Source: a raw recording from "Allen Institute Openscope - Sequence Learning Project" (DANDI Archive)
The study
Head-fixed mice on a running wheel passively watch three 2 s greyscale natural clips (A, B, C). Two-photon imaging covers four visual cortical areas, two depths each, in random-order sessions before and after A-B-C training, to test whether neurons come to predict a learned sequence.

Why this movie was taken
It is one excerpt of many, not chosen for its content and possibly uneventful. Awake male mouse 683238 (108 days, Cux2-CreERT2;Camk2a-tTA;Ai93), 3 earlier training sessions on record; primary visual cortex, 255 µm deep, 18 min into the session. GCaMP6f in upper-layer excitatory neurons brightens when a cell fires. Left: fluorescence, fixed contrast. Right: same field as dF/F against each pixel's clip median, 0% black to +32% white; flickering speckle is noise. 142 frames, 0-59.32 s, about 0.42 s apart (4 raw frames averaged, so fast events blur); 1.21 µm per pixel, each panel about 390 µm wide. Smoothed; motion-corrected by the authors. Running speed 0 throughout. Onsets (s): grey -1.2, C 0.8, C 2.8, A 4.8, B 6.8, grey 8.8, B 10.8, C 12.8, A 14.8, grey 16.8, B 18.8, B 20.8, C 22.8, grey 24.8, C 26.8, C 28.8, A 30.8, B 32.8, grey 34.8, C 36.8, C 38.8, B 40.8, B 42.8, grey 44.8-52.8, A 52.8, A 54.8, grey 56.8, C 58.8.

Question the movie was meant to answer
Which cells, if any, change in brightness, when, and does this relate to the clip or grey screen shown?

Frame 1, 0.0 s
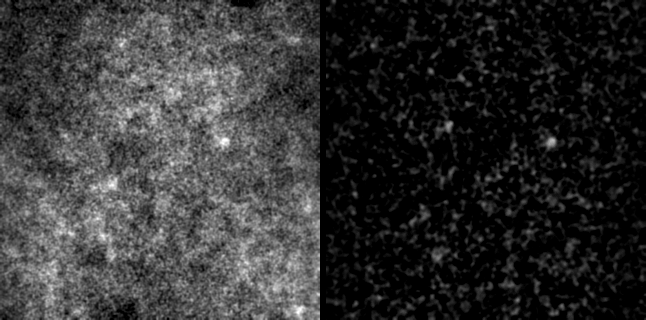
These are excitatory pyramidal neurons of upper-layer primary visual cortex, about 255 µm down, in an awake mouse sitting still. Retinal signals reach them through the thalamus and layer 4, and they also receive input from neighbouring pyramidal cells, local inhibition and feedback from higher visual areas. Each spike lets calcium in through voltage-gated channels; GCaMP6f binds it and brightens, then fades over some hundreds of milliseconds, so the signal is a delayed, smoothed report of firing. In other recordings such cells fire sparsely, each preferring particular image features. The clips test which cells each scene drives, and whether A-B-C training makes neurons anticipate the next clip or respond when the order is broken.

Now, 1.2 s into grey, the population is mostly quiet. One neuron stands out: a compact, soma-sized spot right of centre, bright in raw fluorescence and clearly above its own median, so it has probably fired recently. A fainter spot to its left may be a second active cell, but is closer to noise. The diffuse glow is probably neuropil and out-of-focus fluorescence. With only one frame, the bright cell's activity could be spontaneous, a response to grey, or calcium lingering from before the excerpt. Clip C begins at 0.8 s.

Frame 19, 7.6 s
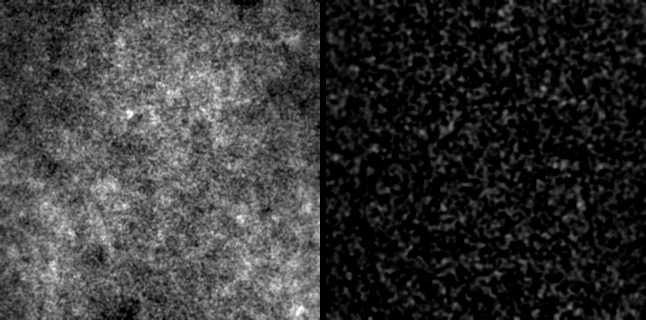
Different pyramidal neurons fire briefly and in turn, consistent with sparse coding in which each clip feature recruits few cells. At 1.3 s, early in C, a neighbour of the first cell brightens while that cell fades, so its earlier signal was a passing transient. At 2.9 s, just after C repeats, at least four well-separated neurons are lit in one sample, the broadest recruitment so far. The repeat has run only 0.1 s, so late C or chance is the likelier cause. An elongated signal, perhaps a dendrite, appears higher up at 2.5 s; a soma beside it peaks at 3.4 s and has largely faded by 3.8 s, when a left-of-centre cell is strongly active.

At 5.0 s two other cells are bright, near the top and bottom edges. A has run only 0.2 s, so late C firing is as likely as an A response. Two more fire at 6.7-7.2 s, across the change from A to B, and by 7.6 s none clearly exceeds noise.

The whole field brightens 0.5 s into C and reaches its lowest point 1.5 s into A. Neuropil calcium, focus or detection could each do this. Single occurrences cannot separate clip tuning from spontaneous firing.

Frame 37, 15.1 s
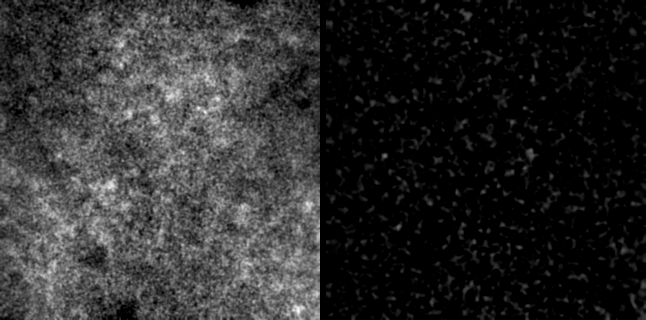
Sparse firing continues, and two pyramidal neurons outlast the others. At 8.4 s, 1.6 s into B, a left-sided soma fires briefly and is silent by 8.8 s, as B gives way to grey. At 10.1 s, 1.3 s into grey, a soma right of centre is strongly active; it stays raised to 10.9 s and is silent by 11.4 s. It lies about 34 µm from the opening cell, so it is a different neuron. A delayed response to clip offset and spontaneous firing both remain possible.

At 12.2 s, late in B, a neuron near the midline fires, and at 12.6 s a second, about 70 µm below it, joins. By 13.9 s, in C, the upper one has almost faded while the lower is still bright. GCaMP6f usually decays faster than this, so the lower cell probably kept firing or fired again across the clip change. It is quiet by 15.1 s, early in A. Neither cell was lit at the end of the previous B, so B alone does not drive them reliably; variable responsiveness, the preceding stimulus or chance could explain the difference.

The whole field rises through this B and falls sharply at 12.6 s, 1.8 s in, much as it did late in the previous B, and it brightens again 0.6 s into C, as before. Such recurrence hints at a clip-locked signal from the neuropil.

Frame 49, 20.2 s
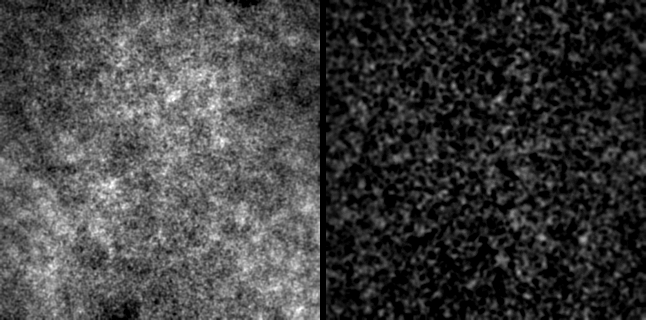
The network moves from silence to a brief run of firing that straddles the end of A and the grey screen. Nothing is clearly active at 15.1 or 16.0 s. At 16.4 s, 1.6 s into A, one neuron low on the right fires strongly, and it is equally bright at 16.8 s as A ends. Late A is therefore its likelier drive, although the same neuron also fired at 2.9 s as C repeated. It fades through 17.2 s to a weak residue at 17.7 s, as expected for GCaMP6f decay.

By then, 0.9 s into grey, new neurons are lit near the top edge, on the left and below centre. These could be delayed offset responses, grey-driven or spontaneous firing. The top cell is fading at 18.5 s as a neuron in the upper left corner brightens; that one stays raised at 19.4 s, so its firing began before B. No strong soma right of centre appears in the grey frames, which weakens the offset-response idea for the 10.1 s cell.

From 19.4 to 20.2 s, in B, the whole field rises, as it did in both earlier B clips. Three rises in three passes make clip-driven neuropil more likely than focus drift.

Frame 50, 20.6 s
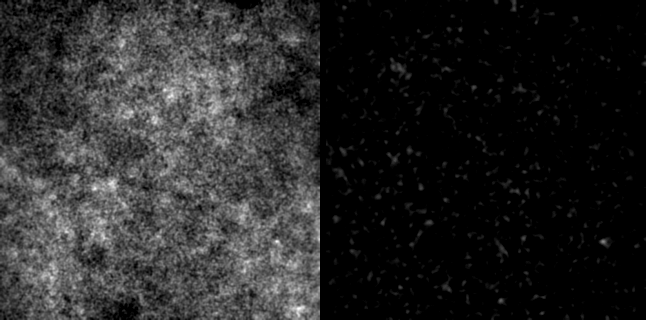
The population is nearly silent as B ends, with at most one pyramidal neuron, low on the right, weakly active at 20.6 s, 1.8 s into B. A compact, roughly soma-sized spot rises there in dF/F and is also visible in raw fluorescence, at a place that did not stand out at 20.2 s. Its amplitude is close to noise, so a brief event in one cell is possible rather than established. The weak spot about 25 µm to its left at 20.2 s has gone, so it too was either brief or noise.

The rest of the field drops within one 0.4 s sample, as it did 1.6-1.8 s into both earlier B clips. Three falls at the same point in three passes suggest a clip-locked decline in neuropil activity; a chance focus shift would not be expected to keep this timing. In other work, neuropil in mouse V1 follows visual stimuli more reliably than neighbouring somata do [PMC5519560]. So the clip may shape the summed activity of many processes even when few somata stand out.

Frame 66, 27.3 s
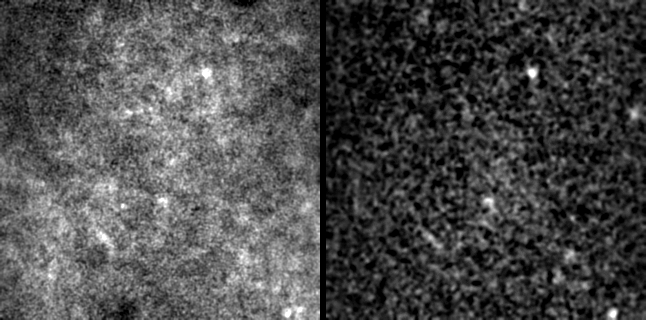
The population goes from near silence to firing in several neurons around the time C replaces grey. In the repeated B, a left-sided soma fires at 22.3 s, 1.5 s into the clip, and has gone by 22.7 s. It sits where a soma fired 1.6 s into B at 8.4 s, so it is probably the same neuron, and a candidate for a late-B feature. At 24.0 s, 1.2 s into C, a soma right of centre fires strongly; it is the cell that fired in grey at 10.1 s, so C is not its only trigger. At 24.8 s, as C ends, two neurons that fired together at 2.9 s, also about 2 s after C began, light up again.

Grey at 25.2 s brings a left-sided soma with a diffuse halo, probably nearby dendrites and axons active too. It is weak by 26.1 s, when one of the late-C pair reappears left of centre.

At 26.9 s a neuron near the lower-right edge is already lit. At 27.3 s, 0.5 s into C, signals appear above and below centre, with weaker ones elsewhere, including a dendrite-like streak. The cell above centre also peaked 0.6 s into C at 3.4 s. The whole field brightens sharply, as it has at this point in all five C clips so far, which favours clip-driven neuropil over focus change.

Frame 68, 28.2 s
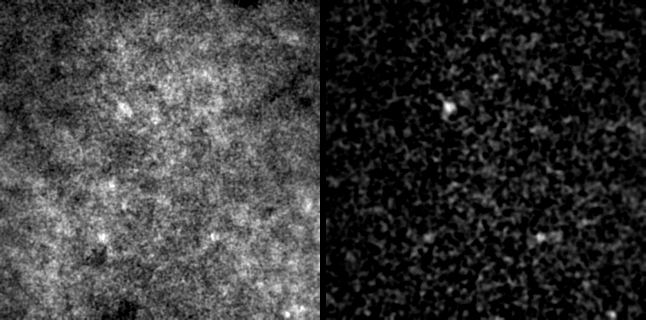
Firing passes between different pyramidal neurons during the first 1.4 s of C, more as a relay than a sustained response by one group. The cells above and below centre that were lit at 27.3 s are dark by 27.8 s, so they probably fired only a few spikes. At 27.8 s a lower-left soma lights up where the dendrite-like streak lay, so that streak was probably part of this cell, or its soma blurred by motion, rather than a separate process.

By 28.2 s that cell has nearly faded, while a neuron left of and above centre fires strongly and another, at lower right, weakly. The cell near the lower-right edge fades gradually, as calcium clearance would predict. Such succession would fit cells tuned to different moments of the clip, but chance spontaneous firing remains possible; the C repeat at 28.8 s offers a test. The field-wide rise is subsiding too, as it did from about 1 s into the earlier C clips, so the neuropil response seems tied to the first second of C.

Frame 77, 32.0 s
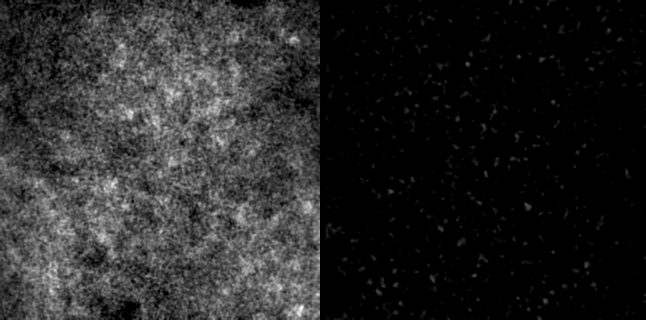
Two pyramidal neurons fire at matching moments of successive C clips, a hint of clip-locked activity. The cell left of and above centre and the lower-right cell, active 1.4 s into the previous C, had faded by 29.4 s. Both are bright again at 30.3 s, 1.5 s into the repeat. A shared image feature may drive them, but neither was lit at this phase in the four earlier C clips, so the response is unreliable or coincidental.

The repeat is not an exact copy. A right-edge neuron is strongly active at 29.4 s and still bright at 30.7 s, suggesting continued firing. Right of centre, the neuron that fired 1.2 s into C at 24.0 s is lit at 29.9 s, peaks at 30.3 s and then fades. A lower-left soma, about 27 µm from the one seen at 27.8 s, is bright from 30.3 to 31.1 s and weaker at 31.6 s, in A; it is one of the pair seen at the end of two earlier C clips. Adaptation, variable excitability or spontaneous firing could explain the differences.

By 32.0 s, 1.2 s into A, no cell clearly exceeds noise. The whole field has dimmed, as it did about 1.5 s into the first A and through much of the second, which points to a neuropil decline tied to A.

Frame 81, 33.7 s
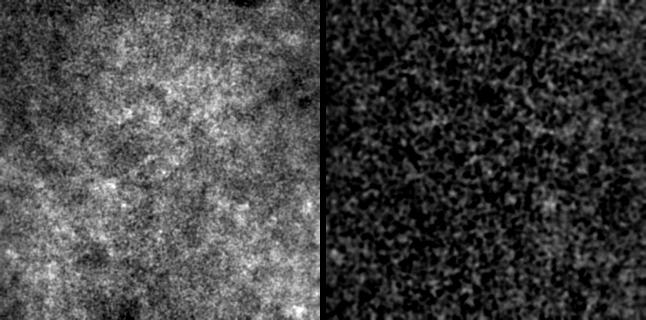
Few neurons fire through late A, then a widespread calcium rise follows the start of B. At 32.4 and 32.8 s, three small, faint spots stay raised in the same places, two near or left of centre and one near the left edge. That persistence argues against noise, so a few cells or processes probably fired weakly. The one left of and above centre coincides with the neuron that was bright from 30.3 to 31.1 s, so it probably fired again or still holds some calcium.

By 33.2 s, 0.4 s into B, the whole field is brighter, and more so at 33.7 s. A rise of this kind has now followed the start of every B, including the immediate repeat at 20.8 s, where it built up from 21.0 s. Such repetition makes visually driven neuropil the best explanation, since drift in focus or detection would not be expected to follow the clip. At 33.7 s a diffuse patch below and right of centre slightly exceeds its surroundings. It may be a neuron starting to fire with nearby neuropil, but a single frame cannot establish a B response.

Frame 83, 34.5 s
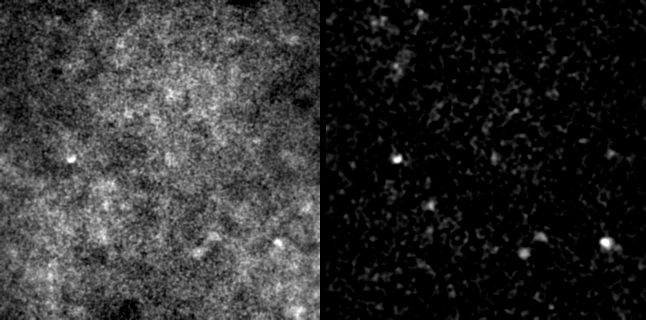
Several pyramidal neurons fire in turn late in B, and one of them has now done so in three B clips. At 34.1 s, 1.3 s into the clip, a soma below and right of centre fires strongly and a lower-right neuron moderately. By 34.5 s the first has largely faded, probably after one brief burst, while the lower-right cell stays bright, so it probably kept firing. A left-sided neuron, faint at 34.1 s, becomes strongly active at 34.5 s. It lies exactly where a soma fired at 8.4 and 22.3 s, each time 1.3-1.7 s into B, and it has not clearly fired at any other time. A late-B feature probably drives it, though it missed the B clips begun at 10.8 and 18.8 s or responded too weakly to tell.

A weaker soma about 30 µm from the fading cell joins in. It is one of the pair that fired late in C at 28.2 and 30.3 s, so C is not its only trigger.

These cells rise or persist while the field dims. The field-wide drop has come at this point, 1.6-1.9 s in, in all five B clips, which strongly favours a stimulus-linked fall in neuropil activity. The patch at 33.7 s did not develop into a clear soma, so it was probably neuropil or noise.

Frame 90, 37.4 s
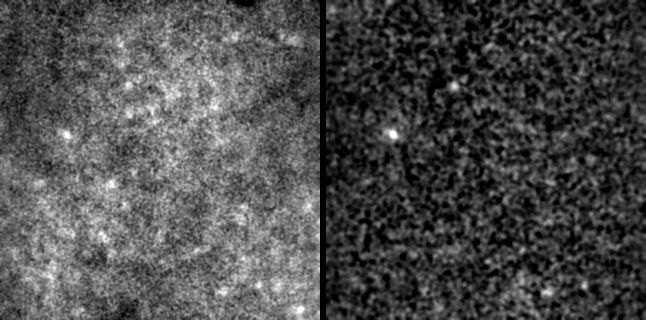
One left-sided pyramidal neuron fires through the later part of grey, while the late-B activity dies out. By 34.9 s only a weak lower-right signal remains from B, consistent with calcium clearance after firing stopped. The cell now active lies about 30 µm above the left-sided neuron of 34.5 s, so it is a different neuron, and it matches the haloed soma seen early in the previous grey at 25.2 s. It is barely raised at 35.3 s, clear at 35.8 s and strongest at 36.6-37.0 s, with a halo that is probably nearby neuropil or its own dendrites. This build-up suggests repeated spikes; it began well before C, so C did not start it. Firing in two grey periods raises the possibility of an offset or grey-related response, but spontaneous firing remains possible. It is dimmer but still bright at 37.4 s.

At that point, 0.6 s into C, small weak signals appear above centre and near the bottom edge as the whole field brightens steeply. The field had crept up from its late-B low before C, but the steep rise comes only once C is running, as in every earlier C, which supports a neuropil response to this clip.

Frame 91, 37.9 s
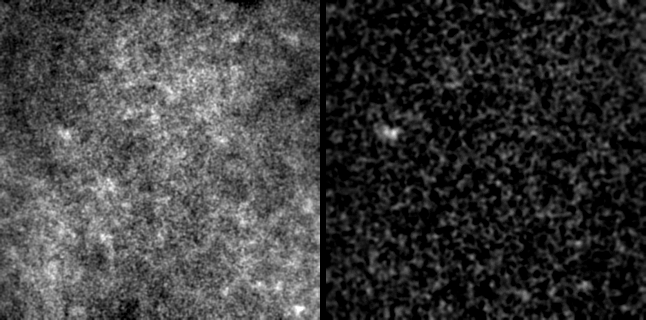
The left-sided neuron that began firing in grey still holds calcium 1.1 s into C, while the weaker onset-time signals die out. It remains above its median at 37.9 s, dimmer and broader than at 37.4 s. This cell has been raised for more than 2 s, longer than GCaMP6f decay after one brief burst should allow. It probably kept firing at a lower rate across the grey-to-C change, and C neither started nor abruptly stopped it.

The small signals above centre and near the bottom edge have sunk to noise, so any somatic C-onset response was brief and involved few spikes. The whole field dims at once, as it has from about 1 s into earlier C clips. That repetition favours a transient neuropil response to the start of C over a focus change. The pair active about 1.5 s into C earlier is not clearly lit yet.

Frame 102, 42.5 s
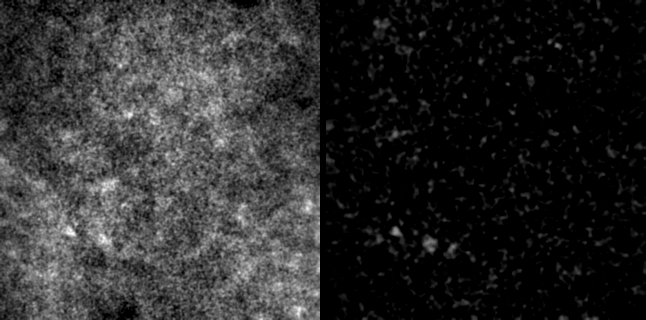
One right-edge pyramidal neuron fires in two bouts across two successive C clips. It is already bright at 38.3 s, 1.5 s into the first, dims by 39.1 s, and is strong again from 39.5 to 40.4 s in the repeat, fading at 40.8 s. The same neuron was bright for much of the previous C repeat. Because its firing here began before the repeat, an immediate repetition is not required. Preference for C features is possible, but it was silent in several earlier C clips, so chance cannot be excluded. The earlier pair does not clearly return at 40.4 s, which weakens its C-locking.

The long-active left-sided neuron fades to a diffuse patch by 39.5 s and then to noise. At 40.8 s a different left-sided soma and two right of centre brighten with a thin dendrite-like streak; B has only just begun, so late C or spontaneous firing is likelier to have driven them. All are silent 0.9 s into B.

By 42.5 s, late in B, three neighbouring lower-left signals, probably somata, rise weakly while the field makes its usual late-B drop, favouring local firing. The left-sided late-B neuron stays silent this time. The next B will test whether any of these repeat.

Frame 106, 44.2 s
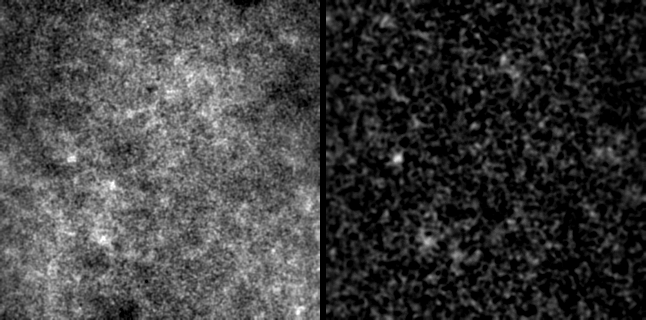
The left-sided pyramidal neuron that has fired late in earlier B clips does so again, strengthening its link to this clip. At 44.2 s, 1.4 s into the repeated B, it lights up strongly at the same site as at 8.4, 22.3 and 34.5 s. It has now fired in four of seven B clips, always 1.3-1.7 s in, and has not clearly fired outside B. A particular late feature of B probably drives it, with a response that varies from pass to pass. In other recordings, V1 responses to a movie are likewise sparse episodes fixed in movie time but variable in gain [PMC8397750].

Earlier, at 42.9 s, just as B repeats, the three lower-left signals have gone and a soma about 30 µm above the middle one is lit. Late B probably drove it, since the repeat has run only 0.1 s. No cell is clear at 43.3 or 43.8 s. At 44.2 s two of the three lower-left signals seem to return weakly near their earlier positions as the whole field brightens.

The right-of-centre and lower-right neurons that fired late in the 32.8 s B are not clearly active, so most of the ensemble varies between presentations of B.

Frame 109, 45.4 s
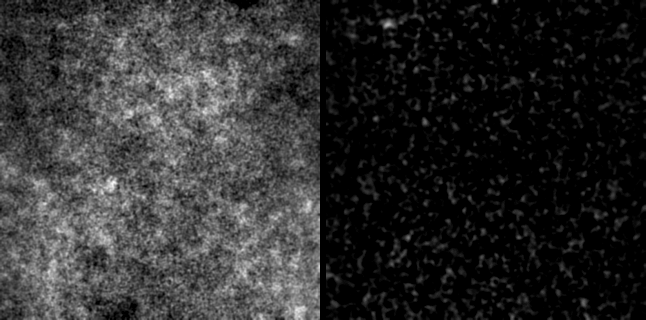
A lower-left pyramidal neuron joins the left-sided one late in the repeated B, so two cells fire in quick succession near the end of the clip. At 44.6 s, 1.8 s into B, the neuron that was weak at 44.2 s becomes strongly active while the field makes its late-B drop, so its earlier rise was probably real firing; the weak signal beside it never develops. The left-sided late-B soma fades meanwhile.

At 45.0 s, 0.2 s into grey, the lower-left neuron is dimmer and another about 30 µm above it is lit. The previous B ended with a similar order, lower-left signals and then a soma above, so late-B features may drive both, though identities are uncertain and two passes cannot exclude chance. Cells at the left edge and above centre also light up, too soon after grey began to credit it confidently.

By 45.4 s these have gone, consistent with brief firing, while an upper-left signal has persisted since 44.2 s, suggesting continued firing across the change.

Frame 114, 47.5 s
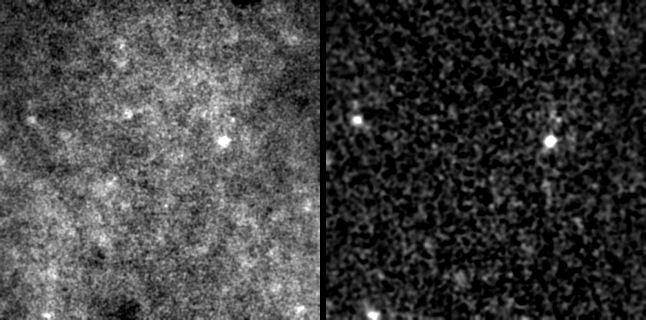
The network keeps firing sparsely without a clip, showing that strong single-cell events here need no image change. The upper-left neuron peaks at 45.9 s, 1.1 s into grey, and fades over the next second, so it probably fired again after B ended. A lower-right neuron flares with it and is gone by 46.7 s, consistent with one brief burst. A weak signal returns around 47.1 s at the site of the lower-left late-B neuron, so that cell probably does not need B.

By 47.5 s three well-separated pyramidal neurons light up within one sample: one right of centre very strongly, one on the left and one at the bottom edge. The first is the neuron that stood out in grey when the excerpt opened. Recurrent or feedback input could have synchronised the three, or chance. Earlier greys in this excerpt lasted 2 s, so this comes 0.7 s after a clip would usually start. A response to the missing clip is conceivable, but one instance cannot separate it from spontaneous firing.

The whole field also brightens gradually without a clip. Internally driven neuropil activity or slow focus drift may therefore add to the clip-locked changes, without accounting for their repeated timing.

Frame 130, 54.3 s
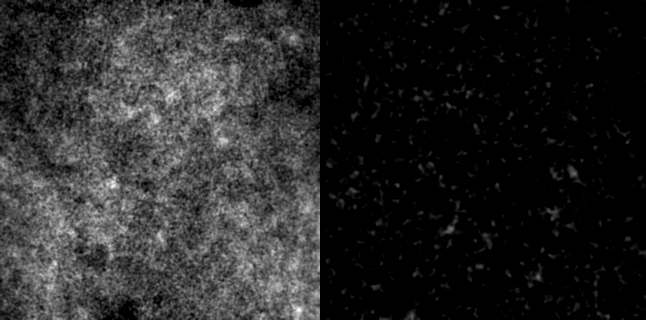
Without a clip, a cluster of pyramidal neurons right of centre keeps firing in overlapping bouts, more sustained than most earlier events. The cell lit at 47.5 s is weak by 48.8 s, when a neighbour about 25 µm away fires strongly. That neighbour stays bright to 51.3 s, too long for one brief burst, so repeated firing is likely, and the first cell is strong again from 51.8 s. A neuron nearer the top is also raised from 49.6 to about 52 s. Local recurrent excitation or shared feedback could drive this, but imaging alone cannot separate them.

At 52.6 s, still in grey, a soma below the pair and an elongated one below centre fire very strongly, among the largest events so far. Both are already dimmer at 53.0 s, 0.2 s into A, when a second soma below the pair is also bright, so A did not start this bout and adds no visible increase to the two strongest cells.

By 54.3 s, 1.5 s into A, all are dark and the whole field has dropped, as about 1.5 s into earlier A clips. The field swings are about a third smaller in dim tissue than in bright tissue, so they come mainly from labelled processes; screen light leaking into detection would add equally everywhere. Reduced neuropil activity is the likelier reading.

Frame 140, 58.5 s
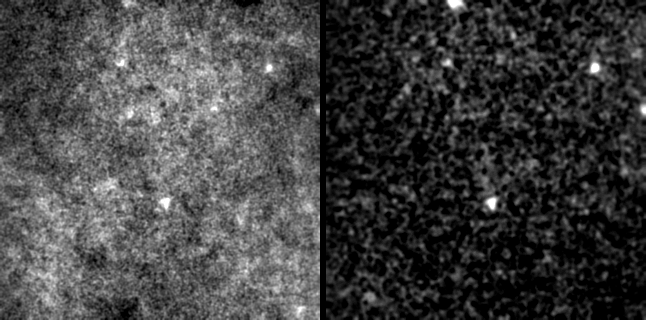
Sparse firing resumes across the two A clips, then a broader set of pyramidal neurons becomes active in grey before any new clip. At 54.7 s, 1.9 s into the first A, the low-right neuron that fired late in A at 16.4 s is bright again, and it is weakly raised once more at 56.4 s, 1.6 s into the repeat. It has thus fired late in three of five A clips, which suggests a late-A feature, although it also fired at 2.9 s as C repeated. At 55.1 s, 0.3 s into the repeat, a soma left of and above centre fires strongly, leaving a weak residue at 55.5 s. Early A could have driven it, but so could late features of the previous A. At 56.4 s a left-edge neuron is weakly raised.

At 56.8 s, just as grey begins, a top-edge neuron is already bright, so grey did not start it. It stays so through 58.5 s, suggesting repeated firing. Somata below centre, at upper right and at the right edge are lit at 58.5 s, with a weaker one at upper left, 0.3 s before C. This could be expectation, shared feedback or spontaneous firing. The right-edge cell lies about 115 µm from the earlier C candidate, so it is a different neuron.

The background rises unevenly through unchanging grey, so some neuropil activity or drift is independent of clips.

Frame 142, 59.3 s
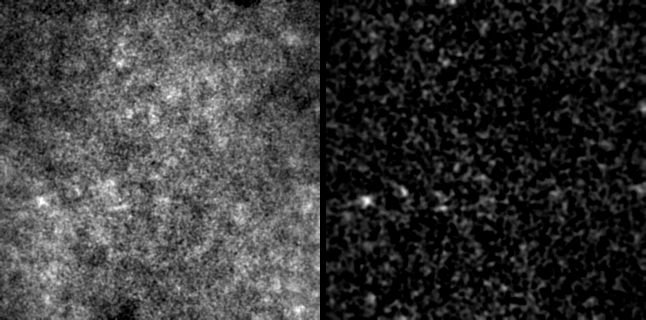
The burst of firing that built up in grey dies out as C begins, leaving only a few pyramidal neurons active. By 58.9 s, 0.1 s into C, the below-centre soma is dark and the upper-right one nearly so, while the weak upper-left neuron becomes strongly active and a left-sided soma lights up. The upper-left cell was already rising in grey and C has barely begun, so ongoing activity probably drove it. The top-edge and right-edge cells stay bright, then fade by 59.3 s.

At 59.3 s, 0.5 s into C, a new soma about 45 µm further left is moderately active, beside the residue of the left-sided one. Early C could have driven it, or chance. Short horizontal streaks nearby suggest brief tissue motion, which may exaggerate the losses.

The field is dimmer here than at 58.5 s, but it started from an unusually bright grey and remains above its median. All eight earlier C clips stood above the median about 0.6 s in, so this weaker, incomplete pass does not overturn a neuropil response to C. Across the excerpt most cells fire briefly without a clear link to the clips; the left-sided late-B neuron is the best-supported exception.

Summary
Upper-layer pyramidal neurons in primary visual cortex combine thalamic and layer 4 drive with local recurrence, inhibition and feedback. Spikes admit calcium, and GCaMP6f reports it with a lag. Here somata fired sparsely: usually none to a few were bright at once, scattered across the field and mostly fading within about a second. Several lit together at 2.9 s as C repeated, at 30.3 s in C, and at 52.6 s in grey. Some stayed raised for 2 s or more, across stimulus changes (35.3-38.7 s) or without a clip (48.8-51.3 s), which suggests repeated firing. Beneath this, the whole field rose and fell with the clips: about 3% up 0.6 s into C, a rise through B and a sharp fall 1.6-1.9 s in, and a dip about 1.5 s into most A clips. These swings were larger in bright than in dim tissue and probably report neuropil, which in V1 follows visual stimuli more reliably than single somata [PMC5519560]. Focus changes may contribute.

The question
The movie answers this in part. Individual somata clearly change, and most show no established link to the stimulus. One does: a left-sided neuron fired at 8.4, 22.3, 34.1-34.5 and 44.2-44.6 s, always 1.3-1.8 s into B, in four of seven B clips and at no other time clearly. The field-wide signal is also tied to clip and moment: it stood above its median 0.6 s into all eight full C clips and fell late in all seven B clips. Shuffling the clip labels rarely or never gave such matches. Weaker candidates are a low-right neuron late in three of five A clips (16.4, 54.7 and 56.4 s, but also at 2.9 s), a right-edge neuron in C (29.4-31.1 and 38.3-40.8 s), and a pair late in two C clips, one of which also fired in B. Strong firing in grey (47.5-52.6 s) shows that clips are not required. One excerpt cannot test sequence prediction.

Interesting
1. The left-sided late-B neuron fired when B followed A or B, but not clearly when B followed grey or C. It may combine a B feature with recent context. The B link is fairly secure, the context effect speculative. Sorting many B trials by the preceding stimulus, before and after training, would test it.

2. Right of centre, two neurons about 25 µm apart handed prolonged firing back and forth during long grey (47.5-53.4 s). This could reflect local recurrent excitation or shared feedback. The firing is fairly certain, the coupling speculative. Correlations across all grey periods, then stimulation of one cell while imaging the other, would test it.

3. The field-wide signal carries a distinct time course for each clip, although few somata do. It may reflect axons and dendrites summed over many inputs. Confidence is moderate. A similar profile appears in another random-order session of this mouse, but only weakly in a training session. Imaging with an activity-independent label would rule out optical causes.

